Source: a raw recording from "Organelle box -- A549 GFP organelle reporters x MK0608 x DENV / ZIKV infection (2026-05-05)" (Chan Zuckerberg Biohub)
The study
Live A549 human lung adenocarcinoma cells carrying one GFP organelle marker and one mCherry virus reporter are filmed with or without dengue or Zika virus, and with the viral replication inhibitor MK-0608 or its solvent DMSO.

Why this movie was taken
It is one of 16 fields of well F4 (Zika virus, DMSO vehicle), part of a systematic collection; nobody chose it for what it shows. Uninfected wells with DMSO (F2) or 30 µM MK-0608 (F3) share the marker and fixed contrast. Top left: GFP-TOMM20 (mitochondrial outer membrane), a maximum projection that may not span the cells' whole depth. Top right: label-free phase, one plane. Bottom left: mCherry pAL17, a ZIKV translocation sensor; from general knowledge, such sensors are anchored in the endoplasmic reticulum and move to the nucleus if cut by the viral protease. Bottom right: merge, GFP green, mCherry magenta. Spinning-disk confocal, 0.353 µm per pixel. Four frames, 0, 6, 12 and 18 h after the first; filming began a few hours after virus was added, dose not given. Gamma 0.7; bright parts may saturate. No bleaching, drift or focus correction. Cells can move, divide or detach unseen between frames.

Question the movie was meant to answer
Do the sensor's location, the mitochondria and the cells' appearance change over 18 h in the virus-treated well, and if so, when and in which cells?

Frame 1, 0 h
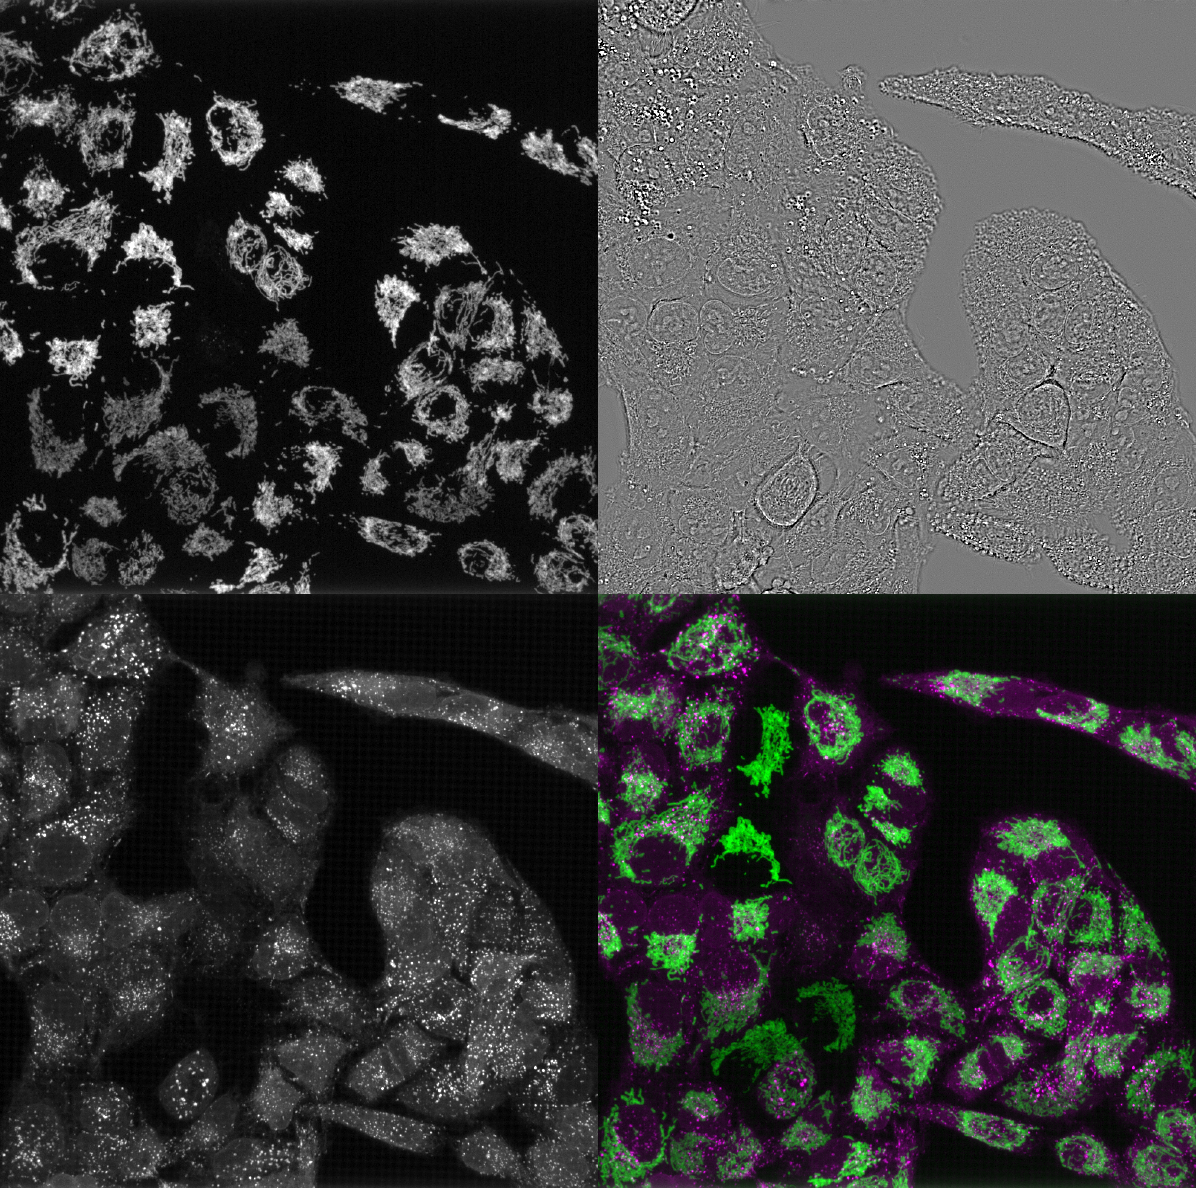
These A549 cells form epithelial islands with free edges, and each cell can be read for mitochondrial organisation and viral protease activity. TOMM20 marks the outer mitochondrial membrane, where it helps import proteins. Zika virus translates its polyprotein at the endoplasmic reticulum and cuts it there with NS2B-NS3. That protease should also release the sensor's mCherry to enter the nucleus, so nuclear gain would report viral translation within that cell rather than mere exposure to virus.

A few hours after virus addition, the population looks largely intact. Most cells keep threadlike mitochondria, either ringing the nucleus or gathered on one side of it, and phase shows mostly flat, adherent cells. The sensor lies through the cytoplasm and in bright puncta, with no nucleus standing out clearly above its cytoplasm, as expected if little protease has accumulated. The puncta are possibly mCherry held in lysosomes, or sensor aggregates, and need not reflect infection.

Expression is mosaic: several cells with well-labelled mitochondria have almost no sensor, so they cannot report cleavage. A few cells are already compact with sharp phase outlines, and some at one edge of the island are packed with refractile granules or vacuoles. Division, crowding or stress could explain these; infection cannot be assigned from this frame.

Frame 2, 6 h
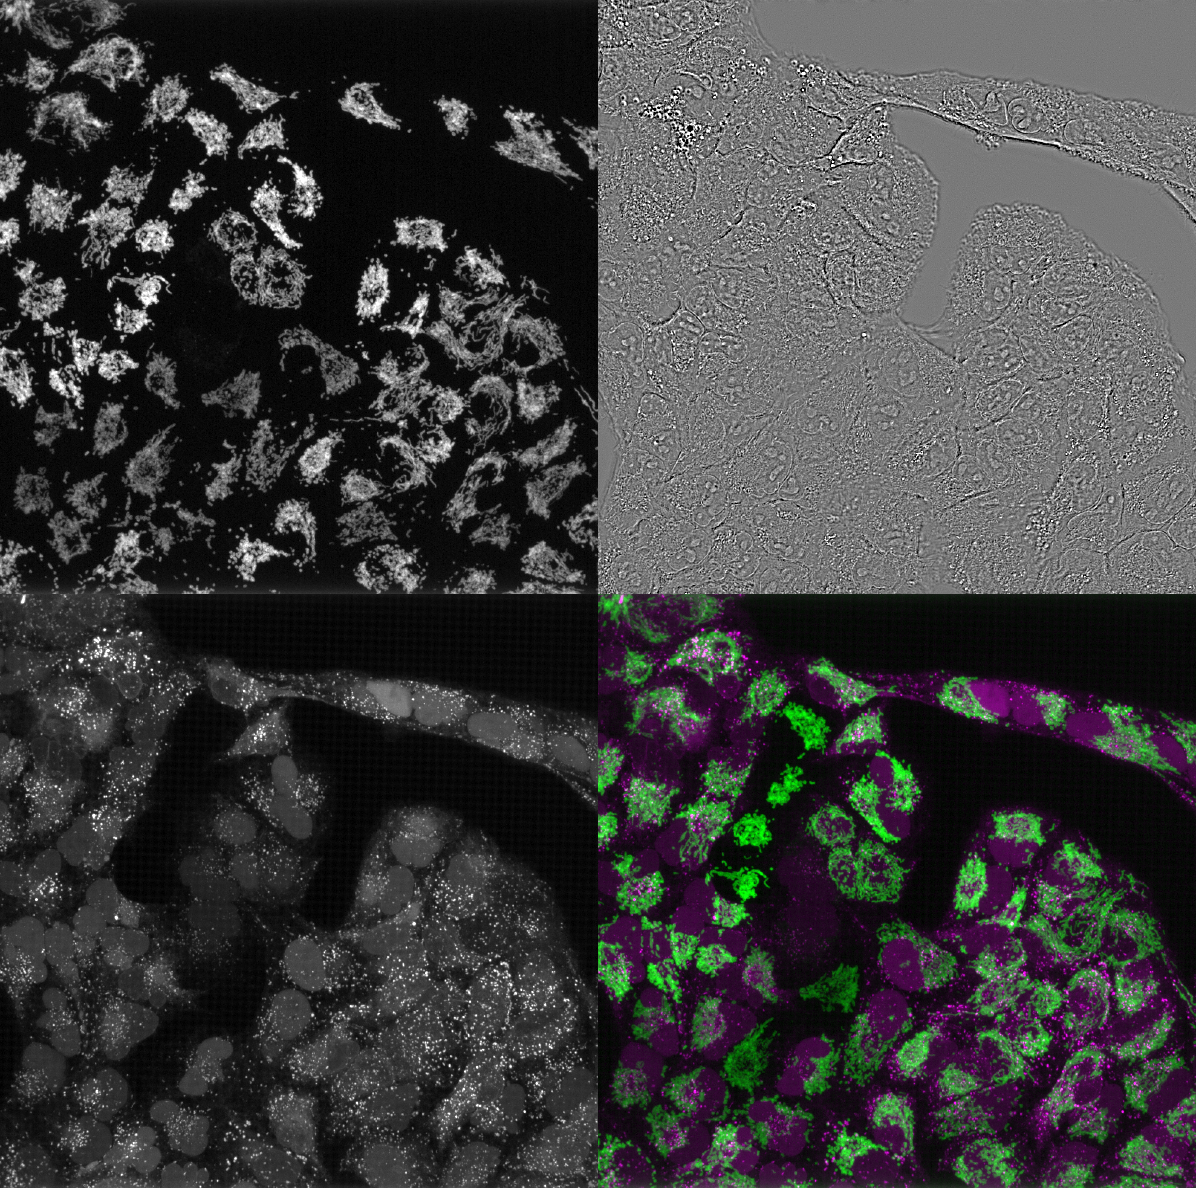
Many cells now move sensor mCherry into their nuclei, consistent with viral protease releasing it from the ER. Nuclei stand out as smooth discs, clearest in the cellular strand and much of the main island; the clear ones reach about 1.7 times their surroundings, against about equal at 0 h. That would mean infected cells have translated enough viral polyprotein to make active NS2B-NS3. Uninfected wells, with DMSO or MK-0608, show only faint discs and no such shift, which argues against imaging stress or spontaneous release. The change falls within one 6 h interval here, but another field of this well has hardly begun, so infection is not synchronous across the well. On the more crowded side, contrast is weaker and puncta remain prominent, so some cells may lag or be uninfected. Several responding nuclei are already notched or lobed.

Mitochondria look shorter in some cells, including some sensor-poor ones, while others keep long threads. Across the field the share of short, round fragments has barely moved, so general fission is not yet established. Cells remain flat and adherent, and the two sharply outlined cells are no longer distinct, so nuclear mCherry appears without obvious widespread death. The cells also keep spreading: the strand's tip, separate at 0 h, has met the island.

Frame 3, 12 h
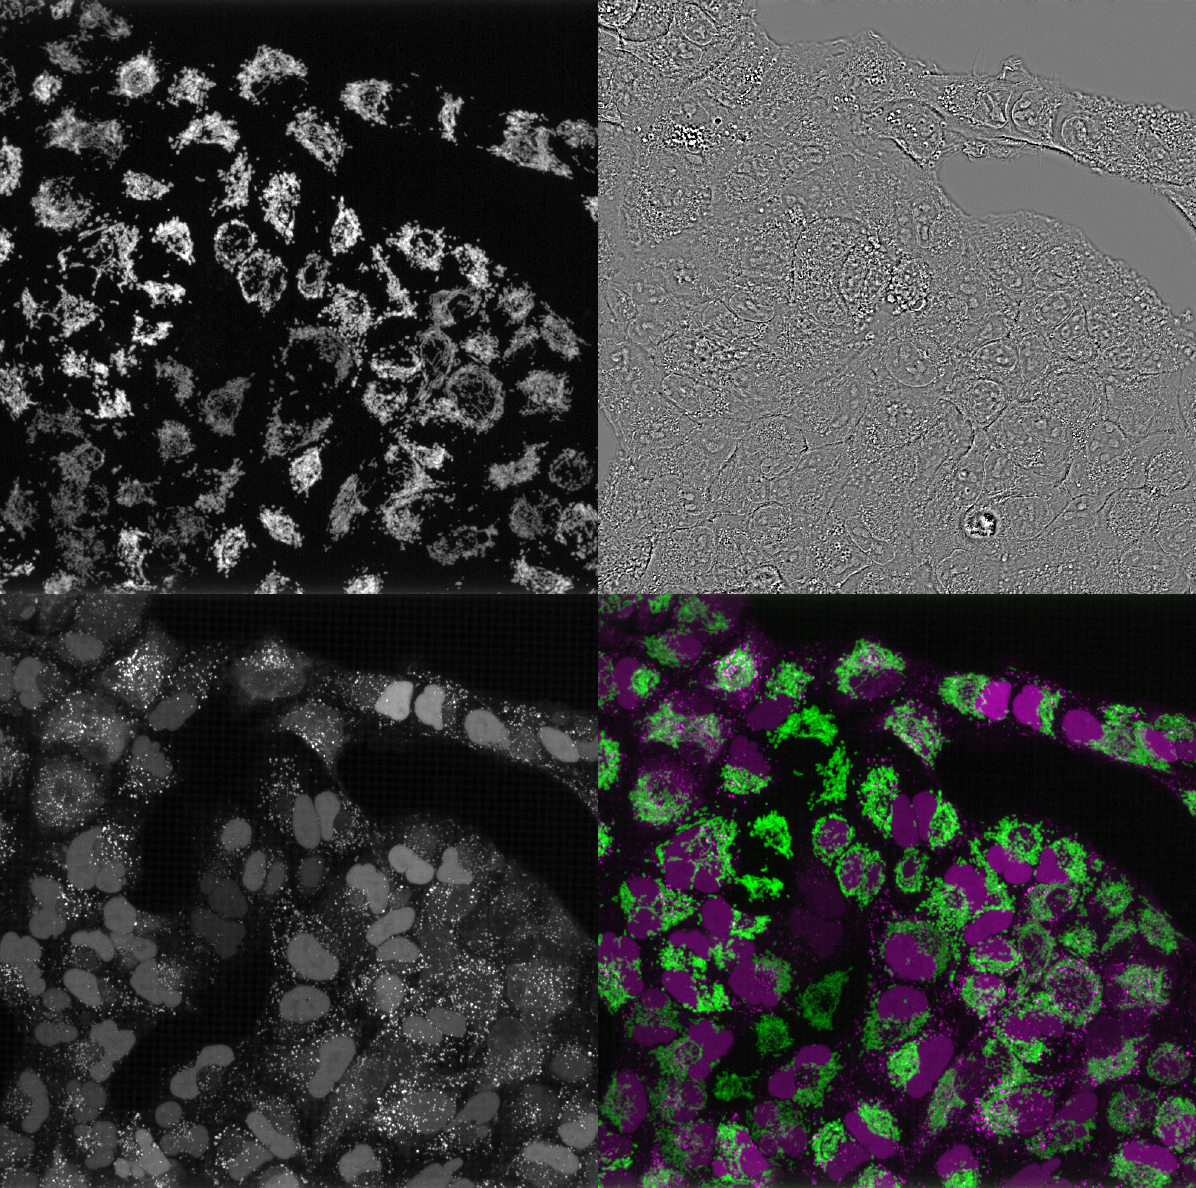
Viral protease probably continues to cut the sensor: nuclear mCherry brightens while the surrounding cytoplasm dims, so clear nuclei now hold about three times the signal around them across most of the strand and island. Uninfected cells show no such change by this time. The response is not universal. Several cells toward the island's outer free edge still lack nuclei brighter than their cytoplasm, so they probably lag or remain uninfected.

Mitochondria now fragment measurably: short, round pieces rise from just under half to 54% of mitochondrial objects, while long threads persist in some of the cells without a nuclear signal. A second field of this well shifts similarly and the uninfected fields do not, which strengthens a link with infection, although sensor-poor cells with short mitochondria cannot be assigned. Many nuclei are kidney-shaped or lobed, as some already were at 6 h. In other cells, Zika replication compartments grow, merge and converge beside the nucleus (PMC10754076); such a mass could press into it, but the ER is not labelled here.

The cells still spread: the two lobes have joined and closed much of the cleft. One newly rounded, refractile cell could be dying or dividing, and a granular patch appears where the lobes met, but widespread detachment is absent.

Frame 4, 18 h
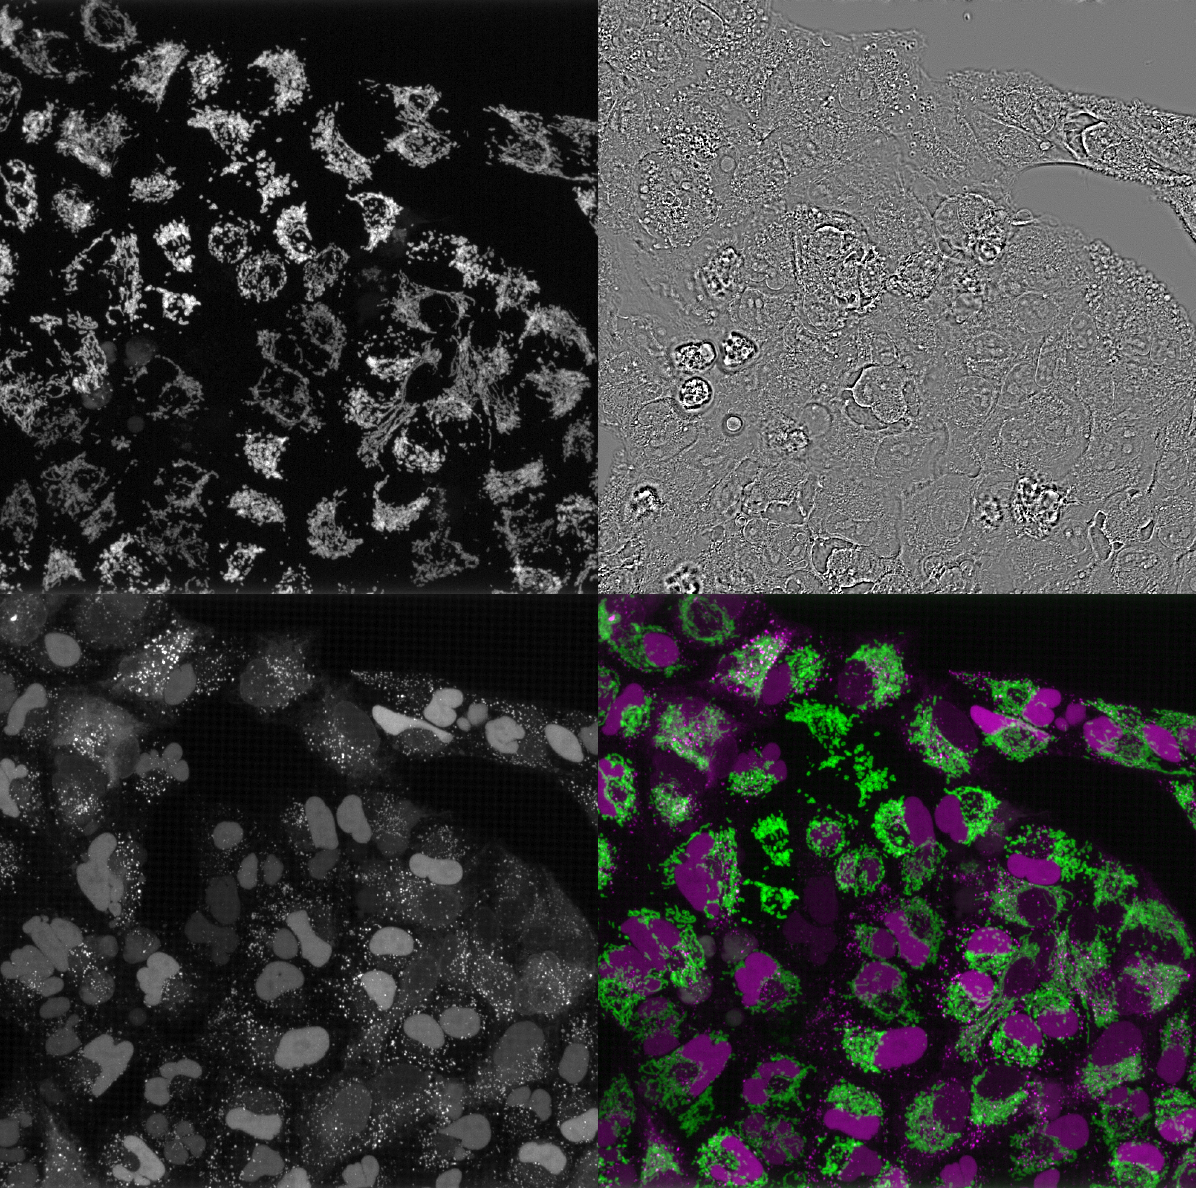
Some cells now enter what is probably death: phase shows several new rounded, granular bodies scattered through the still-adherent sheet, and strongly refractile area about doubles since 12 h. Three in the main island carry faint, diffuse GFP without mitochondrial threads, as expected of dying cells or their remnants, though height above the layer could also blur them. Uninfected fields show no comparable rise, so late Zika cytopathic effect is the likely cause, although isolated granular bodies occur there too and no death marker is present.

Most surviving cells keep sensor mCherry in their nuclei, and the contrast strengthens to about five times the surroundings in clear responders. Several notched nuclei now cup a rounded zone holding faint residual sensor, with mitochondria massed around it and often sparse inside. Glioblastoma cells with Zika likewise have viral factories surrounded by mitochondria but lacking them inside (PMC8435300), so these zones could be perinuclear replication compartments. Nuclear notching itself is not measurably deeper than at 12 h. Cells along the outer free edge still lack clear nuclear gain.

Mitochondrial fragmentation has levelled off: short pieces remain about half of all objects, with longer rods and threads in some cells and coarse, swollen-looking dots in others. The edges keep closing the cleft, so enough cells remain motile.

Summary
Zika virus makes its proteins at the ER, where its NS2B-NS3 protease should cut the anchored sensor and free mCherry to enter the nucleus; in a similar reporter, dengue drove this from about 8 h after infection (PMC9640912). Nuclear mCherry therefore reports, indirectly, viral translation inside a cell. At 0 h the sensor lies in cytoplasm and puncta, and most mitochondria are threadlike. In clear responders, nuclear mCherry rises from about equal to its surroundings at 0 h to roughly 1.7-fold at 6 h, 3-fold at 12 h and 5-fold at 18 h. Even dim expressers show nuclear gain, so expression level alone does not explain it. Many responding nuclei are notched or lobed, some already at 6 h. Mitochondrial fragmentation becomes measurable at 12 h and then levels off. At 18 h several rounded, granular bodies, probably dying cells or remnants, sit on a largely intact sheet. The cells keep spreading throughout, closing most of the cleft between the lobes, as uninfected cells also do, so infection has not stopped movement.

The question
Largely answered. The sensor's location clearly changes: onset falls between 0 and 6 h in this field, and contrast grows to 18 h in most sensor-expressing cells, but not in several along the island's outer free edge. Uninfected DMSO and MK-0608 fields checked show no comparable change, so virus is the likely cause; imaging stress or crowding alone is unlikely. Mitochondria change modestly and unevenly: short, round pieces go from 47% of objects at 0 h and 48% at 6 h to 54% at 12 h and 51% at 18 h. A second field of the same well shifts similarly, while uninfected fields show no such shift. Sensor-poor cells with short mitochondria cannot be assigned. Phase shows scattered rounding mainly at 18 h, after nuclear gain is widespread, and without a matching rise in uninfected fields. Six-hour gaps hide the order of events within cells. Fields of one well are not independent replicates, and the MK-0608 wells checked are uninfected, so they do not test inhibition.

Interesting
1. By 18 h several notched nuclei cup a rounded zone of faint residual sensor, with mitochondria around it and often sparse inside. In other cells Zika replication compartments converge beside the nucleus (PMC10754076), and factories exclude mitochondria in one glioblastoma line (PMC8435300). Such a compartment may push into the nucleus; abnormal division could also produce lobes. The arrangement is clear, its identity uncertain. Staining for NS3, double-stranded RNA, ER and lamin, with and without MK-0608, would test this.

2. Cells along the outer free edge stay without clear nuclear gain beside responding neighbours, and some keep long mitochondria. They may have escaped infection, been protected by interferon or carry a poorly responding sensor. Persistence of the group is fairly clear; individual identities are not. Staining the same field for viral envelope and an interferon-induced protein, and blocking JAK signalling, would separate these.

3. Timing differs within the well: another field shows little nuclear gain at 6 h, more at 12 h, and many unresponsive cells at 18 h. Uneven virus delivery, spread from first-infected cells or local cell state could explain this. The difference is clear between the two fields, its cause is not. Frequent imaging of all fields, with a block to viral spread, would test it. Sensor puncta, by contrast, dim similarly in uninfected fields, so their dimming is no evidence of cleavage.

